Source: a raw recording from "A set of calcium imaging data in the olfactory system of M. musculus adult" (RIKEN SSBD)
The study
In vivo two-photon GCaMP imaging of the adult mouse olfactory system (sensory neurons, their axon terminals in olfactory bulb glomeruli, and mitral/tufted cells), comparing activity during nasal airflow and during odors at several dilutions.

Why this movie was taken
It is one trial of a guaiacol/acetophenone series that includes continuous and periodic airflow. Here the odor is guaiacol 1:1000 with continuous airflow in place of sniff pulses (both inferred from file labels); the odor itself may be pulsed. The cells are olfactory bulb mitral/tufted cells, probably dendrites in glomeruli (inferred); GCaMP variant not recorded. Both panels show the same 509 x 24 µm strip. Top: gray fluorescence, lightly smoothed. Bottom: change from the 47-52 s mean, blurred; black no change, red +30%, yellow +80%, white +150% or more, blue -25%, cyan -50%. The 207 frames, 0.106 s apart, each average 3 scans and cover 47.0-68.8 s of a 76 s recording. Stimulus times are not recorded; odor onset near 54 s is only inferred from sampled trials of the series. There is no motion or bleaching correction, so drift or fading can mimic signal changes. The trial was not chosen for its content and may be uneventful.

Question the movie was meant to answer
Does mitral/tufted cell calcium change around the odor period under continuous airflow and, if so, where, when and in which direction?

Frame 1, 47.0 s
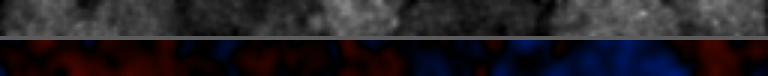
Mitral and tufted cells, the output neurons of the olfactory bulb, appear here probably as dendritic tufts in a row of glomeruli. GCaMP labels patches roughly 45-90 µm wide, separated by dim gaps, which fits glomeruli cut by a narrow strip. In each glomerulus, axons of sensory neurons sharing one odorant receptor release glutamate onto these tufts, while periglomerular and short-axon cells inhibit them and granule cells inhibit their lateral dendrites deeper in the bulb. GCaMP therefore reports the balance of excitation and inhibition as dendritic calcium. Sensory neurons can also respond to airflow itself, and airflow helps set glomerular activity without an odor [PMC13116878], so steady flow may hold the circuit at a tonic level without a sniff rhythm. The trial asks whether guaiacol raises or lowers calcium from that level, and in which glomeruli.

The tufts are now at baseline, before the inferred odor onset, with small, uneven deviations. Calcium signal across most of the widest bright glomerulus sits only about 5-8% below its own 47-52 s mean, while its far neighbor and the outer tufts sit about 3-4% above theirs. The deviation spans much of one glomerulus, so its tufts may share fluctuating input, but one uncorrected frame cannot exclude noise or focus drift.

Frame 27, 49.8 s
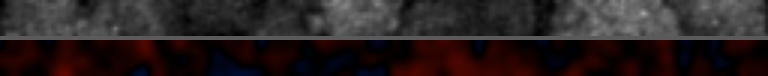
The tufts are still fluctuating around their baseline, with no sustained excitation or inhibition in any glomerulus. The low calcium signal in the widest bright glomerulus was brief: it rose to about 10% above its mean by 48.0 s, along with its far neighbor, then returned close to it. The compact bright glomerulus dipped and rose by about 5-10% between 47.4 and 48.4 s and reached about 12% at 48.9 s, while the dim tufts beside it at times moved the opposite way. By 49.8 s those dim tufts are slightly above their mean and both bright glomeruli are near theirs.

Such quick reversals argue against slow drift or bleaching as the main cause. Because a swing fills one bright glomerulus yet is not shared by the dim tufts next to it, its tufts probably share bursts of sensory input and dendritic coupling, with local inhibition trimming them. Small, rapid brain movements or noise remain possible, particularly in the dim tufts. A guaiacol response would have to outlast or exceed these swings of roughly 10%.

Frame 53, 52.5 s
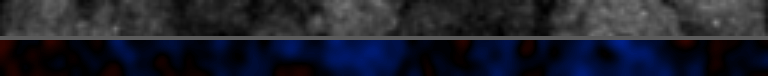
The tufts are still fluctuating before the inferred odor onset, and the compact bright glomerulus now swings most. Its calcium signal rose about 7% above its mean at 50.2 s, fell to 10% below by 50.4 s, rose to about 10% at 51.1 s, then dropped to about 17% below at 52.1 s and is still near 9% below at 52.5 s. The change filled this glomerulus and largely stopped at its borders, which supports shared drive to tufts of one glomerulus.

The widest bright glomerulus was low during both of those rises, but both were low at 52.1-52.5 s, so their relation is not fixed. Most other glomeruli also slid about 5-10% below their means between 50.5 and 52.3 s, so part of the dip may be a common fall in tonic input or arousal, or a small focus shift. Stronger periglomerular inhibition in the compact glomerulus is another guess. Bright spots keep their positions, making sideways movement unlikely. The dip barely exceeds earlier swings and is not yet sustained inhibition.

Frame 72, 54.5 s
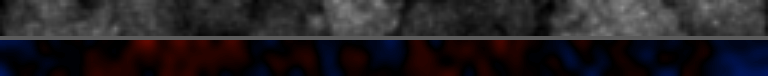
The mitral and tufted cells still show no guaiacol response at 54.5 s, about half a second after the inferred onset. That is too early to rule one out, because valve delay, odor travel and transduction could take up that time.

The 52.5 s dip was not sustained inhibition: by 53.0 s both bright glomeruli were about 10% above their means, and the dim tufts had recovered with them. Both dipped again at 53.9 s, by about 13% in the compact one and 8% in the widest. The compact one rebounded to about 7% above its mean by 54.1 s, while the widest did so only at 54.4 s. By 54.5 s every glomerulus is within about 5% of its mean.

Repeated shared dips could be pauses in common tonic input, but recovery within about 0.2 s also fits brief focus jitter. The dips are irregular rather than evenly paced, so a regular breathing movement is not an obvious source. The unequal rebounds suggest glomerulus-specific drive is probably superimposed, though noise could contribute.

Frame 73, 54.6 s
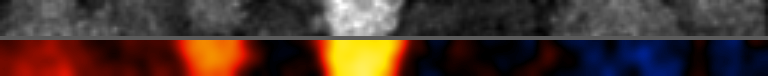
Guaiacol has probably just begun to excite a subset of glomeruli. Within one 0.1 s frame, GCaMP signal in the tufts of the compact bright glomerulus jumps from its mean to roughly 85% above it, and a dimmer glomerulus about 100 µm away reaches about 50%. Tufts farther out on that side rise only about 18%, but their earlier swings stayed within about 6%, so they are probably joining with a short delay. The compact glomerulus's rise is about five times any earlier swing, and both strong rises fill one glomerulus and stop near its edges, which fits receptor-specific sensory input.

So abrupt a rise suggests that many sensory axons released glutamate nearly together. External tufted cells and dendritic coupling, known from other work to amplify such input, may have helped recruit the tufts. A focus shift is unlikely to brighten these two so selectively while the widest bright glomerulus sits about 7% low. That small dip is within its usual range, so it does not yet show lateral inhibition. Whether the excitation lasts remains open.

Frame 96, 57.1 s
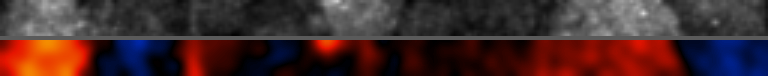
Guaiacol drives the tufts of three glomeruli in a train of four bursts about 0.6 s apart, peaking near 54.8, 55.4, 56.0 and 56.6 s. The compact glomerulus starts about 0.1 s before the outer one. Its GCaMP peaks fall from about 140% above its mean in the first burst to 90% in the fourth, and the dim responder's from nearly 100% to under 50%, while the outer one slips only from about 117-119% to 100%. Between bursts the compact and dim ones sink further each time, reaching about 5% at 57.1 s; the outer one still holds about 40%. The decline probably reflects sensory adaptation or growing inhibition, unequal among glomeruli.

The regular beat suggests pulsed odor. No such beat preceded the odor, and periodic-airflow trials of this series have a 0.6 s sniff interval, so breathing is a poorer explanation.

The widest bright glomerulus beats in opposite phase: it is lowest in the bursts (-13% at 55.0 s) and high in the pauses (18% at 57.1 s), beyond its baseline swings. Lateral inhibition and release, or odor-linked loss of its own airflow drive, could do this. Its far neighbor stays about 10% low.

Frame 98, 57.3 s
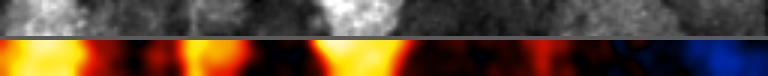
Guaiacol-responsive tufts fire their fifth burst, on the same 0.6 s beat, so the trough at 57.1 s was only the pause between two pulses. Within 0.2 s, GCaMP signal in the compact glomerulus climbs from near baseline to about 90%, the dim responder reaches about 50%, and the outer one goes from about 40% to 93%. More than half of the gain comes in the first 0.1 s.

Rising together suggests a shared drive, probably a renewed pulse of sensory input. The compact burst is about two-thirds and the dim one about half of its first size, while the outer one keeps about four-fifths, so sensory adaptation or depression at the axon terminals is partial and differs among glomeruli. The compact glomerulus no longer leads: all three now start within about 0.03 s of one another.

The widest bright glomerulus falls from 18% above its mean to it as the others rise. It has repeated this opposite movement in every cycle, so it is locked to the odor beat rather than baseline flicker; lateral inhibition is one possible cause. Its far neighbor stays about 12% low.

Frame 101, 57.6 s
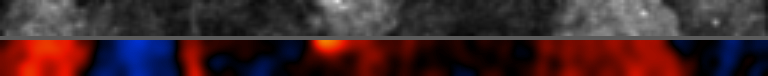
The fifth burst ends almost as fast as it began: calcium in the tufts of all three guaiacol responders collapses together within about 0.3 s. The dim responder leads, dropping from about 50% to its mean. The compact glomerulus falls from about 90% to roughly 10%, apart from one edge patch near 50%, while the outer one keeps about 27%. So quick a decline means calcium entry has largely stopped. A gap in pulsed sensory input is the likeliest reason, with feedback inhibition from periglomerular cells perhaps sharpening it.

The widest bright glomerulus again moves oppositely, rising to about 17%, more than it ever did before the odor, which fits release from lateral inhibition or return of its own input. Small puncta in it and its far neighbor stand out more at the same time. Their positions do not shift, and they now look as distinct as at baseline, so a pulse-linked focus change remains possible but has no independent support. Tufts between the outer and dim responders sink about 13% below their mean, slightly past their baseline swings.

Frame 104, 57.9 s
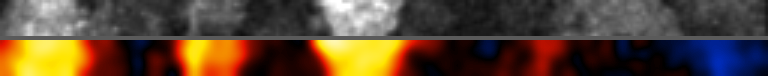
The guaiacol responders fire a sixth burst, about 0.6 s after the fifth, keeping the beat they have held since onset. Tufts of the outer glomerulus lead, with GCaMP signal near 57% above its mean by 57.7 s, and the dim responder is rising at about 20%, its thin bright strip at 35%. The compact glomerulus stays near 12% apart from its edge patch, then jumps to about 70% at 57.8 s. By 57.9 s the outer and compact glomeruli reach about 80-85%, and the dim one levels off near 48%. The compact glomerulus led in the first burst but trails the outer one by about 0.07 s here, so a fixed sensitivity ranking is unlikely.

Common pacing with local differences in timing probably reflects pulsed sensory input, gated separately in each glomerulus by adaptation or inhibition.

The widest bright glomerulus falls from about 16% to near its mean and its far neighbor to about 12% below. Puncta in both fade, so a focus change could contribute, but a regular breathing movement should also have shown before the odor and did not. The tufts between the outer and dim responders return near their mean, so their dip was not sustained inhibition.

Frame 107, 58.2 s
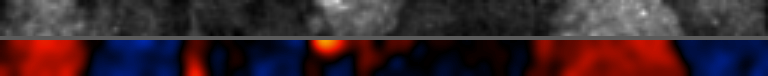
The sixth guaiacol burst ends within about 0.3 s, so calcium entry into the responding tufts has again largely stopped. GCaMP signal falls steadily: the compact glomerulus goes from about 86% above its mean to 5%, the dim responder from about 48% to baseline apart from one thin strip, and the outer one to about 20%. The compact glomerulus's edge patch still holds near 60%, as after the fifth burst. It may be a separately driven dendrite or a juxtaglomerular cell rather than part of the shared tuft response.

The widest bright glomerulus rises in step to about 19%, while the tufts between the outer and dim responders sink about 8-10%. Puncta stand out again, so the whole pattern of the 57.6 s trough repeats after 0.6 s. The common clock is probably the odor pulse rather than breathing, since no 0.6 s beat was present under airflow alone. A pulse-linked focus change cannot be excluded, but it can hardly explain bursts so much larger than baseline swings, and bright spots stay in place.

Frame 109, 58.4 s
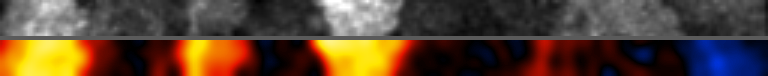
Guaiacol responders fire a seventh burst, again about 0.6 s after the last, so the excitation keeps a regular beat near 1.65 per second. That is the sniff interval used in this series' periodic-airflow trials, so odor is probably delivered in pulses at the same pace; breathing would fit the rate but should have left a beat before the odor.

The order of the sixth burst also repeats. Tufts of the outer glomerulus lead, reaching about 60% by 58.3 s, when the dim responder and compact glomerulus are each near 23%. The compact one then jumps to about 77% at 58.4 s. A repeated lag of about 0.07 s looks less like noise and suggests a glomerulus-specific delay, perhaps later sensory drive or lingering inhibition. Signals resemble the sixth burst's, so adaptation has largely levelled off in the compact and dim glomeruli.

The widest bright glomerulus falls back from about 19% to near its mean, as in each earlier burst, so lateral inhibition, reduced drive of its own and a pulse-linked focus change remain rivals. Its far neighbor has stayed about 5-14% low through troughs and bursts alike, which could be weak sustained inhibition or slow drift.

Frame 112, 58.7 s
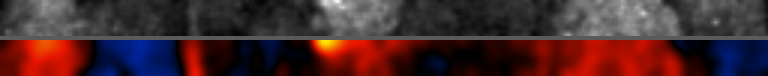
The guaiacol-excited tufts end their seventh burst, reaching a trough about 0.5-0.6 s after the last one and keeping the beat. The dim responder fades first: its GCaMP signal is already falling at 58.5 s, while the outer glomerulus holds near 70% and the compact one peaks near 83%. These two then drop to about 20-25% by 58.7 s, when most of the dim one is at baseline. The compact glomerulus, last to rise, is thus also late to fall, so its drive is probably delayed rather than merely cut short by inhibition.

Two small structures again outlast their glomeruli: the compact one's edge patch, peaking near 80%, and the thin strip in the dim responder, about 20%. The strip matches a thin bright process, perhaps a dendritic shaft that clears calcium more slowly.

The widest bright glomerulus rises to about 21%. Its pauses have grown steadily higher since onset, so beneath the opposite beat it is slowly gaining calcium, perhaps as inhibition from the adapting responders weakens or its own input recovers. Its far neighbor is about 6% below its mean, too little to establish steady inhibition there.

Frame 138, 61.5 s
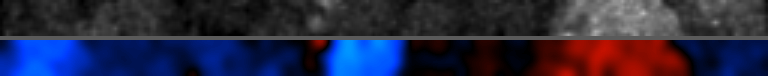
Guaiacol's excitation ends here, and its responders swing into suppression. Their tufts first fire three more bursts, peaking near 59.1, 59.7 and 60.3 s, making ten at 0.6 s intervals since onset. The compact glomerulus still reaches about 80-87% above its mean, but the outer one declines to about 64%. No burst follows the fall from 60.3 s: both cross their means at about 60.7 s and sink to about 33% below in the compact glomerulus and 25% in the outer one by 61.5 s. The dim responder falls only about 11%, and the compact one's edge patch fades about a second later than its tufts.

The compact glomerulus nearly fades into its surroundings, so much of its earlier brightness was probably tonic calcium. The deepest losses fall in the strongest responders, while the widest bright glomerulus stays bright, which argues against bleaching or focus alone. Odor offset followed by sensory adaptation, presynaptic inhibition of axon terminals or lingering granule and periglomerular inhibition could explain this.

When the bursts stop, the widest glomerulus stops its opposite beat too and stays up, peaking near 32% at 61.1 s. That fits release from lateral inhibition, but it falls to 18% by 61.5 s with the responders still suppressed, so its own input probably fluctuates as well.

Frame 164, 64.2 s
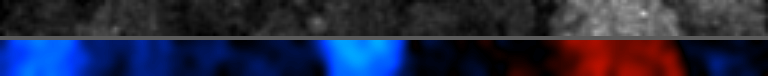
The strongest guaiacol responders stay suppressed throughout these 2.7 s, with no return of bursting. GCaMP signal holds about 33-35% below its mean in the compact glomerulus and 25-29% below in the outer one, while the dim responder is weakly low, by about 3-13%. The compact tufts have also lost their pre-odor swings: frame-to-frame changes have shrunk from about 6% to 1%. They have probably fallen silent, near the resting calcium floor, rather than just being driven less.

This outlasts GCaMP decay and a single burst of fast inhibition. Sensory axons probably deliver less tonic airflow-driven input, through adaptation or presynaptic inhibition; in other recordings, suppressed mitral/tufted calcium nearly always came with reduced glutamate input [PMC8059884]. Persistent granule or periglomerular inhibition, or an afterhyperpolarization of the tufts, is also possible.

The widest bright glomerulus stays above its mean but swings between about 8% and 25%, averaging 17%. Its rise fills the glomerulus and stops at its border. Disinhibition by the quiet responders could lift it, but cannot alone explain swings while they stay flat. Weak lows of about 5-10% elsewhere are close to baseline range.

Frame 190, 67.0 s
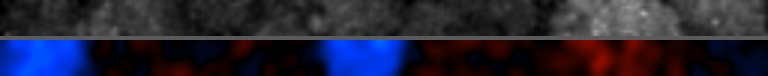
Guaiacol's after-suppression persists in the two strongest responders, now about 6 s after their bursts stopped, but it is easing. GCaMP signal in the compact glomerulus rises from about 35% below its mean to 26% by 65.5 s, sinks again to 32% at 66.0 s, then recovers to about 23% below. The outer one stays nearly flat at 25-29% below, reaching 24% only at the end. These slow shifts in the compact one mean that some input is returning, though no burst occurs. The dim responder is back near its mean by 67.0 s, so the lasting deficit is confined to the glomeruli excited most. That fits reduced tonic sensory input to them, through receptor adaptation or presynaptic inhibition, better than bulb-wide inhibition or bleaching.

The widest bright glomerulus does not hold a steady elevation. It sinks from about 16% above its mean to its mean by 65.8 s, regains about 15% at 66.4-66.8 s and is near 10% at 67.0 s. Because the responders stay suppressed throughout, steady disinhibition cannot explain these swings. Its punctum stays distinct at 66.0 s despite the low signal, so focus alone is also a poor explanation; fluctuating input of its own is more likely.

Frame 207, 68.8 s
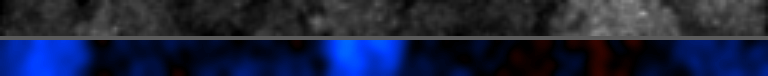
Guaiacol's after-suppression is still unresolved when the movie ends, roughly 8 s after the bursts stopped. GCaMP signal in the compact glomerulus fluctuates between about 18% and 26% below its mean without further net gain, while the outer one creeps from 24% to about 20% below, so recovery is slow and differs between the two. The compact one's small swings show that it is no longer silent, but they remain less than half their pre-odor size, so its tufts probably still lack much of their tonic airflow-driven input. Adaptation of the sensory neurons or presynaptic inhibition remains plausible, but calcium in the tufts alone cannot separate these from lasting inhibition of the tufts themselves.

The widest bright glomerulus rises once more, to about 20% at 67.4 s, then falls to its mean by 67.9 s and stays close to it. With the responders still suppressed, this again argues against steady disinhibition. Its far neighbor and the tufts between the compact and outer glomeruli end weakly low, by about 4-9%. That is baseline-sized and could include slow drift or bleaching, unlike the deep, sharply bounded deficit in the two strong responders.

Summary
Sensory axons sharing one odorant receptor drive mitral/tufted dendrites, here probably tufts in glomeruli, while local interneurons restrain them. From 47 to 54.5 s, tufts fluctuated irregularly within about 10% of baseline (17% at most), often glomerulus by glomerulus, as expected of tonic airflow-driven input, though focus jitter may contribute. At 54.6 s, guaiacol probably began exciting three glomeruli. They fired ten bursts at 0.6 s intervals, the last near 60.3 s. Peaks fell from about 140% above the mean to 80-90% in the compact glomerulus, from 119% to 64% in the outer one, and from nearly 100% to about 45% in the dim one. The widest bright glomerulus beat in opposite phase, with pauses that grew from near baseline to about 26%, and stayed up when the bursts stopped, reaching 32% at 61.1 s before drifting unevenly back to its mean. By 61.5 s the compact and outer glomeruli had fallen 33% and 25% below baseline; they were still 20-25% below at 68.8 s, while the dim one had recovered by 67.0 s. Reduced sensory input or persistent inhibition could explain the after-suppression.

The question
Largely answered for where, when and direction. Calcium rises in three glomeruli from 54.6 s, pulses until about 60.6 s (54.6 and 57.9 s frames), then falls below baseline in the two strongest from about 61 s to the end (68.8 s frame). The widest glomerulus changes in the opposite direction. A repeat trial shows the same glomeruli, ten bursts, opposite beat and after-suppression, so these are reproducible responses. Size, sharp borders and selectivity make drift, bleaching or focus poor explanations. In acetophenone trials the widest glomerulus is excited strongly and then suppressed by 35-40%, so suppression follows excitation rather than location. Opposite swings do not by themselves establish lateral inhibition. Without stimulus times or a no-odor trial, the movie cannot prove guaiacol as the cause, fix odor onset and offset, or separate odor pulses from accompanying airflow changes.

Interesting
1. Bursts recur every 0.6 s from onset despite presumed continuous airflow. The beat is certain; no such beat precedes the odor, and it equals the sniff interval of the periodic-airflow trials, so pulsed odor is probably the pacemaker and breathing an unlikely one. Record respiration and valve commands, then vary the pulse rate.

2. Suppression outlasts excitation by at least 8 s and is deepest in the strongest responders. Guaiacol may remove their tonic airflow-driven input through sensory adaptation or presynaptic inhibition; elsewhere, suppressed mitral/tufted calcium usually came with reduced glutamate input [PMC8059884]. I am confident of the suppression, not the mechanism. Image sensory terminals alongside tufts, vary airflow and block GABA-B receptors.

3. The widest glomerulus beats oppositely to the responders, and in periodic-airflow trials it has the strongest pre-odor sniff beat of the bright glomeruli. Guaiacol pulses may inhibit it laterally, suppress its receptors, or disturb the airflow that drives it. I am confident of the opposite beat, not its cause. Pulse clean air alone and silence the responders.

4. The compact glomerulus leads the outer one by about 0.1 s at onset but trails it by about 0.05 s in later bursts, as in the repeat, and its edge patch outlasts each burst. Adaptation may reset each glomerulus's delay, and the patch may be a separately driven dendrite or juxtaglomerular cell. My confidence is moderate, given 0.1 s frames. Faster imaging with sparse labelling would test both.

